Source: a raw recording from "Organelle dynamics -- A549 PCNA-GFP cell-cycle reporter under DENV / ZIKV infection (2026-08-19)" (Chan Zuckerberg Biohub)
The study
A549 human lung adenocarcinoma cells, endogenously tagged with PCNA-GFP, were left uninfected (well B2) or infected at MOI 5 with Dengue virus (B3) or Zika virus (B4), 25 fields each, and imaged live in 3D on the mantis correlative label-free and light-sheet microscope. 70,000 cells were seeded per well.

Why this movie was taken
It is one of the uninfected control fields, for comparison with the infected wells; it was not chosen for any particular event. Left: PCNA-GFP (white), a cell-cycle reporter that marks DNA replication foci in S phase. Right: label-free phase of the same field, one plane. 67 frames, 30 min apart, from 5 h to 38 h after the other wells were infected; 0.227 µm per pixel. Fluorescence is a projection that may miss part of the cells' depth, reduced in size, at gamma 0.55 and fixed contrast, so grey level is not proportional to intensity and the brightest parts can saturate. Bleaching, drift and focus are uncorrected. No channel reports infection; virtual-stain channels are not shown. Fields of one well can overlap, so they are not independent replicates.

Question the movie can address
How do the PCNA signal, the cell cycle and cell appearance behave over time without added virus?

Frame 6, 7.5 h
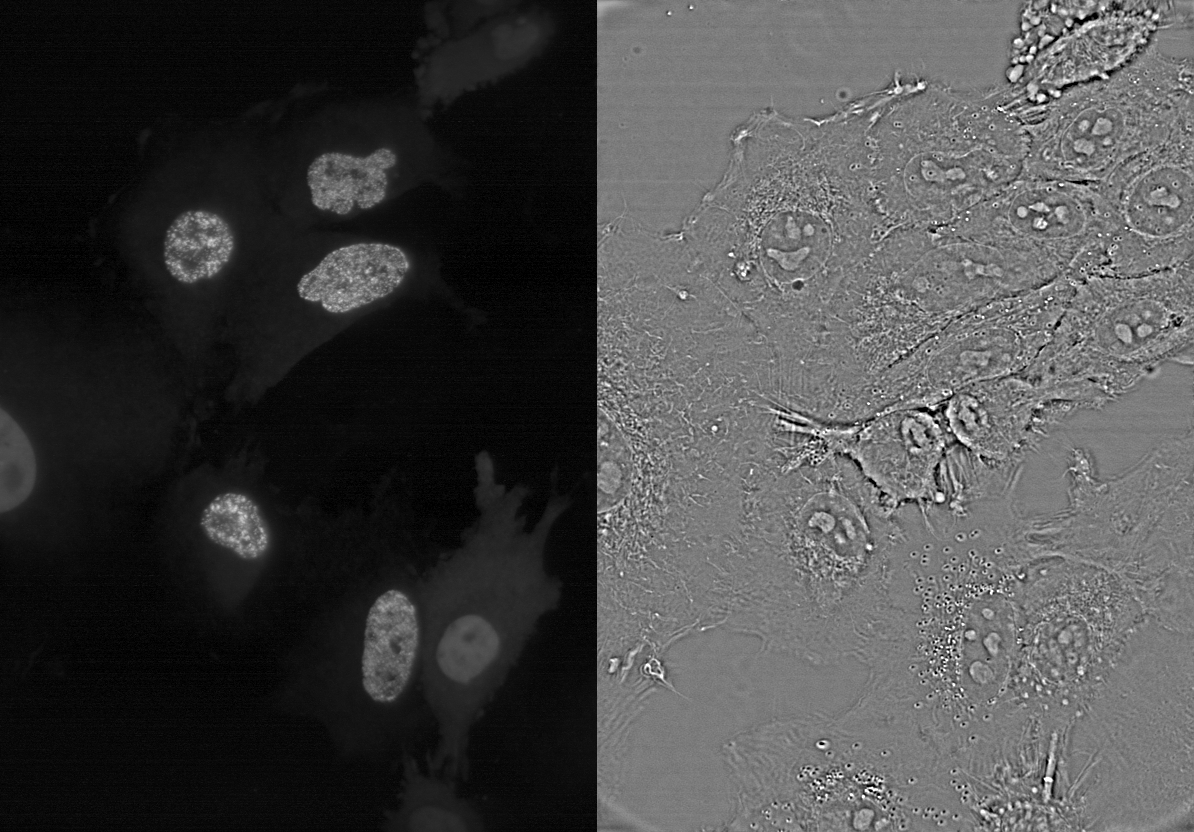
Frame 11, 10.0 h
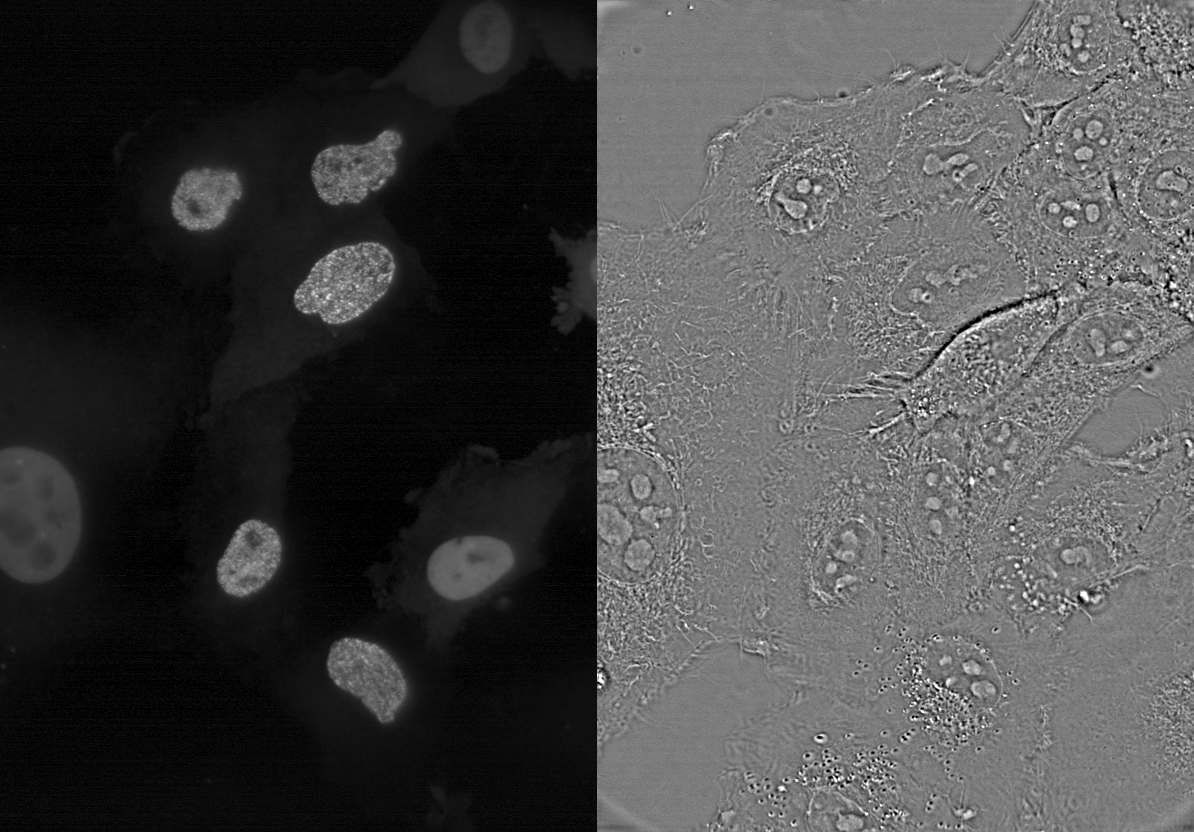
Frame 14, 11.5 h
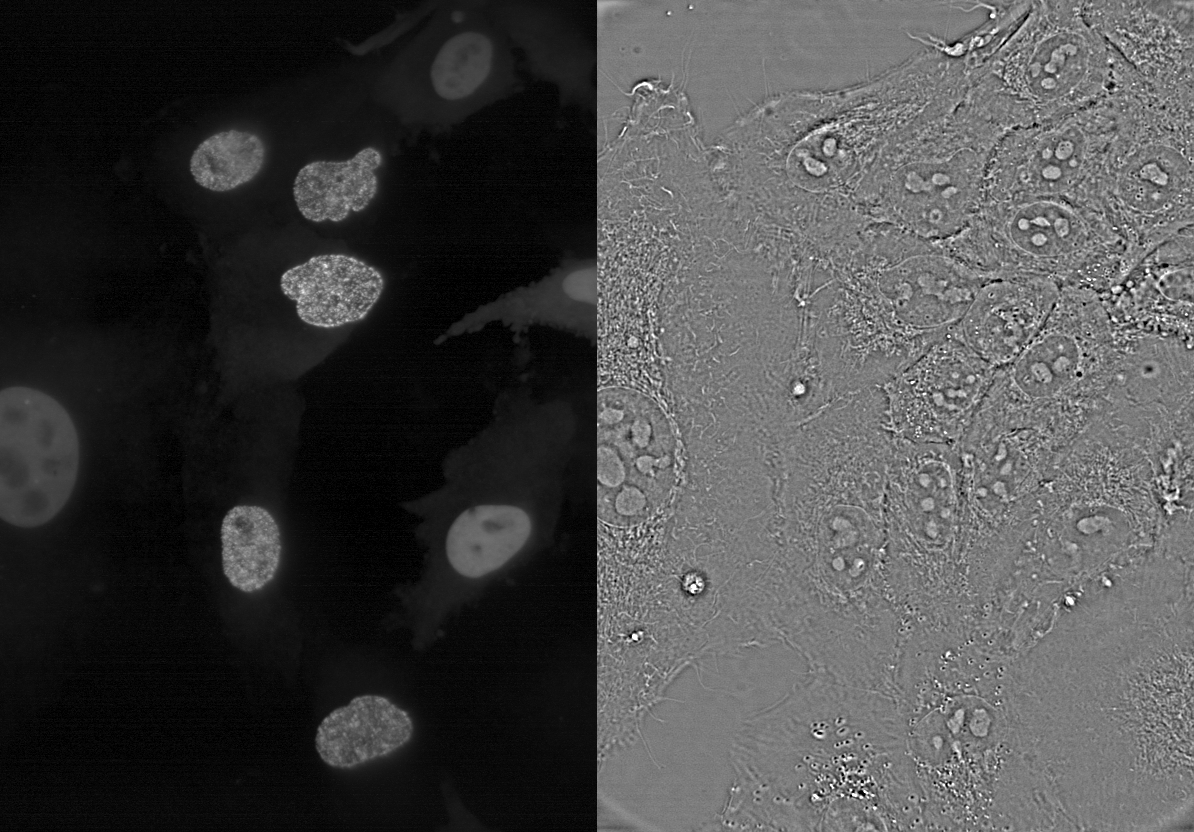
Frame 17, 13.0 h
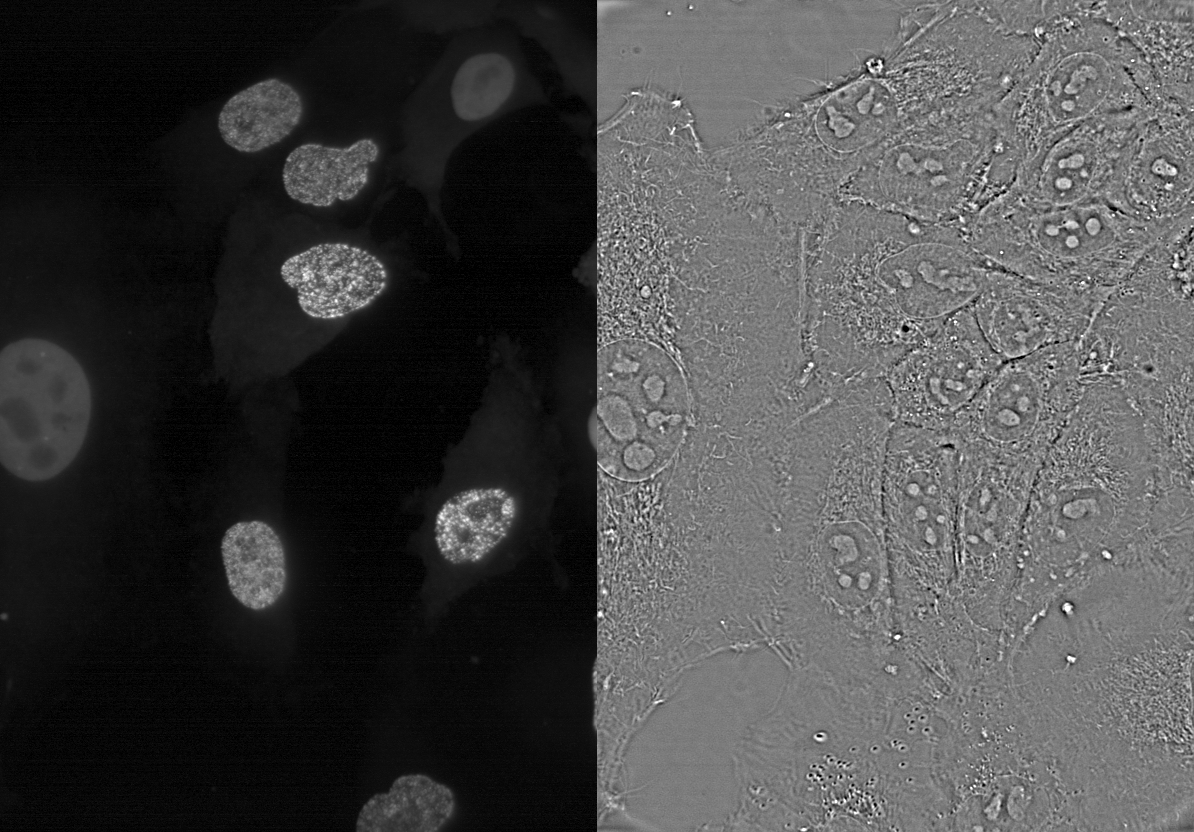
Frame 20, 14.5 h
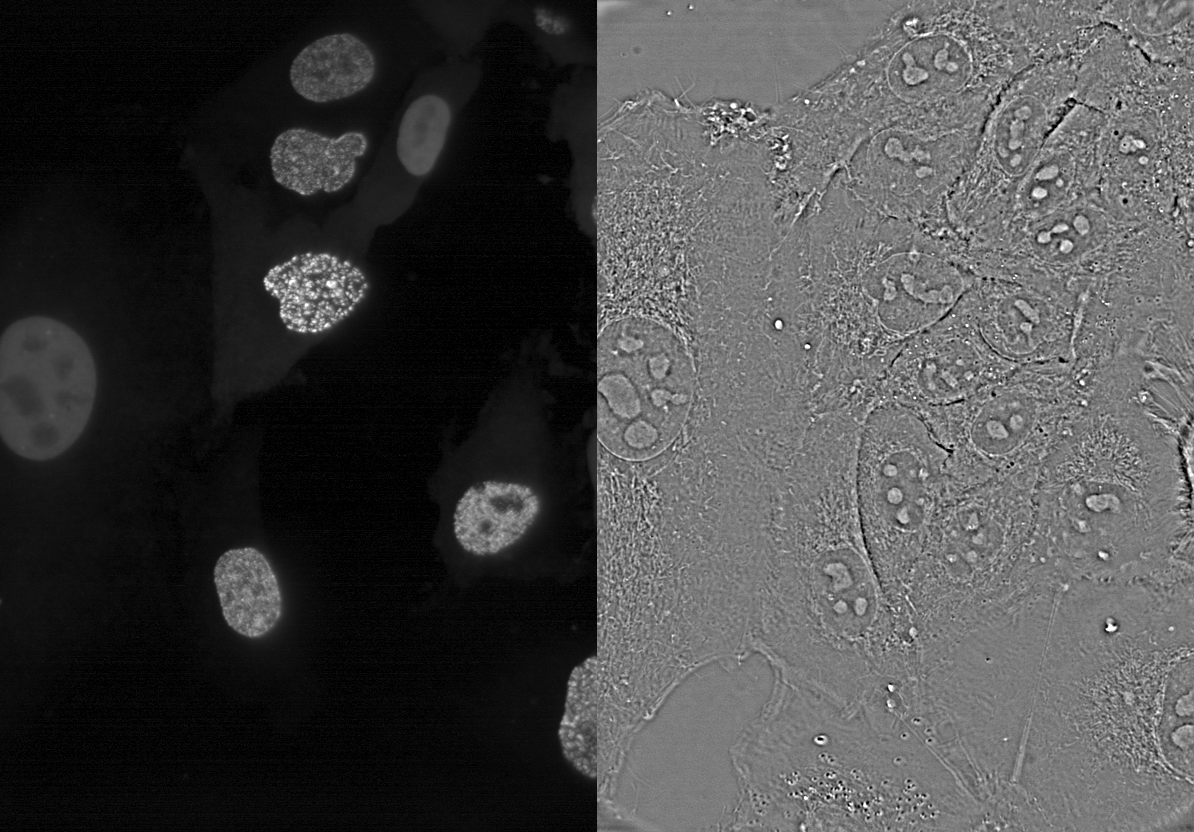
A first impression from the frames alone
S phase repeatedly starts with coarse, bright, often perinucleolar PCNA foci that become finer over the next hours, the reverse of the fine-first order assumed in note 0. Seen in frames: soon after smooth PCNA breaks up, foci are coarse and clumped around dark nucleoli (small lower 7.5 h, lower-right daughter 13.0 h, upper-edge cell 24.5 h, lower daughter 28.5 h), then become more numerous, finer and more even (by about 10-11.5, 14.5-16, 26.5 and 32-34 h). The first foci of the left-hand nucleus at 6.5 h are less clear-cut, but it too is coarser at 7.5-8.5 h than later. Only near the end do foci coarsen again, giving coarse-fine-coarse. Established: the textbook order is many fine foci first, then perinuclear/perinucleolar, then few and large. Inference: S may open with a few strong clusters of adjacent origins before activity disperses, or a slowed early S or transient loading at damaged sites may be shown. The notes explained each case separately; the recurrence across cells is the point. A cell caught at entry could be misread as mid or late S by a single-frame classifier.

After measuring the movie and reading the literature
DNA copying starts in scattered spots, then evens out
In all 32 uninfected lung cancer cell nuclei caught starting to copy their DNA, the replication marker quickly became a strong, patchy pattern of small spots, faded to an even fine grain over about three to four hours, and in those followed to the end generally turned strong and coarse again; the spots did not start around the nucleoli.

What cannot be tested here comes first: with no chromatin, EdU or damage marker, one projection and 30-minute sampling, the mechanism is inference.

At S entry PCNA leaves the diffuse pool and loads at replication sites. The reader saw a coarse, perinucleolar first pattern becoming finer, the reverse of the textbook.

The recurrence is real. In five uninfected fields of one well (possibly overlapping), 32 of 32 detected entries show texture that peaks soon after entry and then falls, as do 5 of 5 in one Dengue-well field. Texture rises fourfold within half an hour, falls by a third over three hours and climbs again later. Focus, bleaching, gamma or saturation do not explain it: neighbouring S-phase nuclei go the other way (0.77 against 1.49) and no pixels saturate. Projection matters, because crowding unresolved spots in a projection lowers contrast by itself.

Is there more than sparseness? Simulated unclustered spots keep the coarse-to-fine ratio flat. In the data it falls in 25 of 28 nuclei, and after removing nucleoli and their rim it still falls in 19 of 24 (p=2e-4). Against this, peak positions look random in the first hour and 5 of 24 nuclei do not follow.

Two parts of the claim fail. S phase does not open with coarse foci: the first frame has wider spots than one hour later in only 7 of 27 (2.49 against 2.96 px), and by +7 h they shrink to 2.33 px. Where the very start is caught, dots are sparse on a smooth nucleus, though in that half width does not grow (2.74 to 2.75 px). Nor are early foci perinucleolar: bright pixels at the nucleolar rim are a third of expectation, with 0 of 26 nuclei enriched, while late S gives about 1. Dark nucleoli outlined by bright surroundings probably misled the eye (inference).

The simplest account is ordinary early S: open domains load first, neighbours join, crowding evens the image. Pure sparseness is the main rival; damage is unlikely but untested.

Print largely contains this. An edge-filtered PCNA signal rises at entry, plateaus or decreases for about two hours, then rises (PMC11311332); a model with spreading clusters fits domain fill-in (PMC4829661); live HeLa imaging shows dozens of small dots at entry (PMC3447815). No paper belongs to the dataset. What is left is a per-cell measurement of a brief, rim-avoiding, usually patchy interval, useful mainly as a warning that texture alone is ambiguous for classifiers.

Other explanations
1. Perinucleolar initiation: 0 of 26 nuclei enriched at the rim; about 3%.
2. Pure sparseness without clustering plus projection: simulated unclustered spots give the falling contrast at a flat coarse/fine ratio of about 0.6-0.7; data after nucleolus exclusion go 0.91 to 0.78 (19/24). Random peak positions at 0-1 h favour this rival. About 15%, and it likely supplies much of the contrast effect in any case.
3. Replication stress, light damage or damage-site loading: no marker, so untested; stereotyped in 32/32 and followed by late patterns of normal look; about 4%. Naturally slow early S (published) is compatible with the best explanation.
4. Imaging artefact: linearisation, zero saturation and opposite trend in neighbours argue against focus, bleaching or display. Nuclear spreading (4292 to 4840 px over about 5 h) and an incomplete projection could contribute.
5. GFP-tag effect: untested; about 3%.

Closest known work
Nearest: PMC11311332 (passages read): edge-filtered (Sobel) PCNA signal rises steeply at S entry, then a 'plateau or decrease lasting approximately 2 h', then increases through mid S and falls. Same up-down-up course; explained there by many small foci; no focus width, clustering or nucleolar distance in what I read.
PMC4829661 (passages read): foci number in live HeLa rises with tau 15 min; model of stochastic firing in euchromatin, spreading and merging clusters with transient enlargement at 2-5 h, slow early S. Its enlargement is along DNA, not image texture.
PMC4829660 (passages read): early S uniformly distributed foci, mid S perinucleolar rings, late bright clusters; first hour not isolated.
PMC3447815 (passages read): HeLa PCNA chromobody every 5 min after thymidine release; 'dozens of small dots' at entry, enlarging around nucleoli in mid S. Synchronised cells.
PMC5464964 (passages read): S onset needs the 'first small replication foci'; granularity described as increasing to a maximum at S end, no early peak mentioned.
PMC4448323 (passages read): early and mid S are the least precisely classified stages.
PMC2851568 (passages read): S phase proceeds through neighbouring domains, starting in open, gene-rich chromatin.
Left as new: per-cell measurement in unsynchronised A549 of the early coarse/fine shift and nucleolar-rim depletion. Older work on perinucleolar first sites is recalled from memory only; searches did not retrieve it.

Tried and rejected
Autocorrelation length as focus size: rejected, since it follows nucleolar shading before entry and early/late was near 1. Peak density: nearly flat (12.8-16 per 1000 px), limited by peak spacing and resolution, so foci were not counted and 'few then many' rests on images. Growth of spot width in the earliest-caught entries: not found. Coarse/fine ratio in whole nuclei at exactly +0.5 h versus +4 h: not significant (15/24, p=0.12), although significant at +1 and +1.5 h and, with nucleoli excluded, at all three. Field-overlap correlation: no consistent shift, not decisive. Nucleus other4-21 (apparent S length 10 h, weak late peak) may be a tracking or focus error.

